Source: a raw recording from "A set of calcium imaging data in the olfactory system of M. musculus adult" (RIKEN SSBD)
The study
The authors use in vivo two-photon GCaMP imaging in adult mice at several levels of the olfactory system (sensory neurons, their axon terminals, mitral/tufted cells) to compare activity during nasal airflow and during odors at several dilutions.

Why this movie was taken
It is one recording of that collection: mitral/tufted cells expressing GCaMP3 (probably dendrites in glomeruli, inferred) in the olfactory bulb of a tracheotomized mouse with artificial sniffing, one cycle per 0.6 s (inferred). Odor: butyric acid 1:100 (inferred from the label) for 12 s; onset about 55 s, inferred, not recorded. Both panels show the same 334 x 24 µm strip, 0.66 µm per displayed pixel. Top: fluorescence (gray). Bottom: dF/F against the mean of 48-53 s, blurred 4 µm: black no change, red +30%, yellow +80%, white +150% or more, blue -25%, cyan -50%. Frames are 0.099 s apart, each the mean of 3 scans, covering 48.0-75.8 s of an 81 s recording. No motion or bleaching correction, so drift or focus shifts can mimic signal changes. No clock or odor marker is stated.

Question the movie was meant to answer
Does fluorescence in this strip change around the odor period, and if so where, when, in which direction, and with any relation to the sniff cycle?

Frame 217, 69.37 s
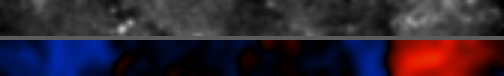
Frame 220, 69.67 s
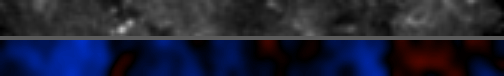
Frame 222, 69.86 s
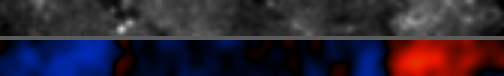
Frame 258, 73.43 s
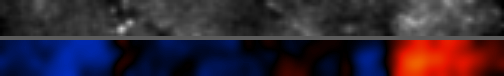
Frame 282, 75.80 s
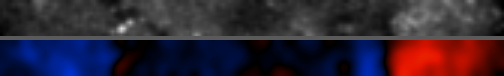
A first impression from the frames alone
One glomerulus develops a growing, sniff-paced after-response once the odor should be gone. Frames and notes: after a missed volley near 67.4 s and a brief dip of about 6% below baseline, the far-end tufts pulse again about every 0.6 s. Peaks grow to about 56% by 72 s, roughly four times the pre-odor swing of about 9%, then ease to 42-49%. The notes record the same build-up in three other trials of this field. Simple recovery from desensitization should stop at the pre-odor level. Inference: sensory neurons or their terminals become more sensitive to airflow, periglomerular inhibition is depressed after odor, or dilute butyric acid washes out slowly onto a high-affinity receptor. A silent gap followed by several seconds of growth is not what simple monotonic washout predicts, but washout as desensitization recovers could produce it.

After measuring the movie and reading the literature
One glomerulus pulses again after odor ends
In 4 of 4 trials of one mouse olfactory-bulb field, the earliest of three regions excited by butyric acid skipped one sniff after the odor period and then pulsed with every sniff for the rest of the clip, about three times more strongly than before odor, while the other two fell below baseline; the cause is untested, and traces of odor are the likeliest.

First, what is missing: no odor trace, blank-air trial, second field, second animal or terminal imaging was available. The pattern is seen; its cause is untested.

Seen: in this strip butyric acid excites a left region, a mid-right region and a far glomerulus, which rises first in 4 of 4 trials. About 12 s later all decay. Left and mid-right settle below baseline with weak sniff modulation. The far glomerulus dips by 5-8.5%, shows no upstroke for one 0.6 s bin in 4 of 4 trials, then pulses on every sniff to the end of the clip. Swings end 2.9-3.7 times the pre-odor swing in 4 of 4. In the main movie peaks grow from 19% to 55% and ease to 43-48%; easing occurs in 3 of 4. Troughs rise too, so the effect is partly tonic. The build-up is less tidy than described: the first pulse after the pause already exceeds the pre-odor mean in 4 of 4, movie 16 first declines, and movie 20 grows mainly in its tonic part.

Drift, bleaching, averaging, blur and baseline choice do not produce a sniff-locked rise confined to one glomerulus that follows a later odor onset in movie 20. Axial focus could not be checked.

Inferred: simple return from desensitization cannot overshoot threefold. I favour residual acid acting on a sensitive channel that is recovering (about 50%). The far glomerulus leads within the sniff in 4 of 4, and its post-odor pulses come 109-124 ms later than its odor pulses in 4 of 4, as with weaker drive. Glomeruli tuned to butyric acid are reported as very acid-sensitive (PMC9352350).

Several measurements go against this. The lag does not lengthen as washout should make it; it shortens slightly in 4 of 4. The middle strip is delayed after odor as well. In movie 17 post-odor phase equals airflow-only phase, though in 3 of 4 trials it is earlier. The effect never ends within the clip. Disinhibition from the silenced regions (25%) and stronger airflow drive (12%) therefore remain.

The record has no paper text, and the source paper was not found. The nearest paper opened reports lasting mitral/tufted off-responses, but in glomeruli largely separate from the on-responders (PMC13066794). What may be new is an early on-glomerulus that pauses one sniff and regrows, in four trials of one field. Decisive tests: photoionization trace, blank air, stopping airflow after odor, axon-terminal imaging, and a dilution series.

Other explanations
Bulb-circuit rebound or disinhibition, about 25%. For: other odor-activated regions fall below baseline; off-responses by release of inhibition are proposed for mouse mitral/tufted glomeruli (PMC13066794). Against: those regions are near plateau by 13-14 s after onset while the far one grows to 16-19 s in 4 of 4, unless rebound is slow; the middle strip does not rebound.
Potentiated airflow (mechanosensory) drive, about 12%. For: same 0.6 s pacing; in movie 17 post-odor phase equals pre-odor phase (lags 114-119 against 113 ms). Against: in 3 of 4 trials pre-odor pulses are later still (lags 154-171 ms against 109-124 ms), although a stronger drive can itself advance phase; the other two responding regions lose airflow modulation.
Depolarization block relieved during washout, about 7%: the far glomerulus fires on every sniff in odor, which is against it.
Other, including cortical feedback, about 5%. Artefact (drift, focus, bleaching, display), about 1%.
Recovery from desensitization to baseline with nothing added: contradicted by the roughly threefold overshoot in 4 of 4.

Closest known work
Nearest opened: PMC13066794, mouse mitral/tufted glomerular off-responses persisting after odor. Same: suppression of odor-activated glomeruli and lasting post-odor excitation. Differs: there on and off ensembles are nearly exclusive; here the earliest on-region is the one excited afterwards. Left as possibly new: a one-sniff pause and sniff-by-sniff regrowth in an on-glomerulus (passages read only, not the whole paper).
PMC3578271 (opened): transient off-responses of juxtaglomerular neurons, not regrowth of an on-glomerulus.
PMC4585128 (opened): prolonged odor lowers later glomerular responses for minutes; opposite sign.
PMC9352350 (opened): high acid sensitivity; no after-response in passages read.
PMC6597857 (opened): mitral responses to one inhalation outlast sensory input; shorter scale.
PMC8474650 (abstract only): bulb contribution to adaptation.
Patterson et al. 2013, odor afterimages: memory only; the id tried was not in the collection.

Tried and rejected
Clock-locked artefact: movie 20 shifts with its odor. Lateral drift: at most 0.3 binned pixel where printed. Global brightness or bleaching: other regions fall while this rises. Repeated frames: none. Frequency change: none in movies 19, 17, 16. Grey-panel dF/F gives larger percentages (up to 126%), probably from a raised display black level, so the decoded panel is used. Phase as a decisive test of odor against airflow: failed to decide; movie 17 and the lack of later delay speak against a simple reading. Literature on depolarization block gave no mouse glomerular match.

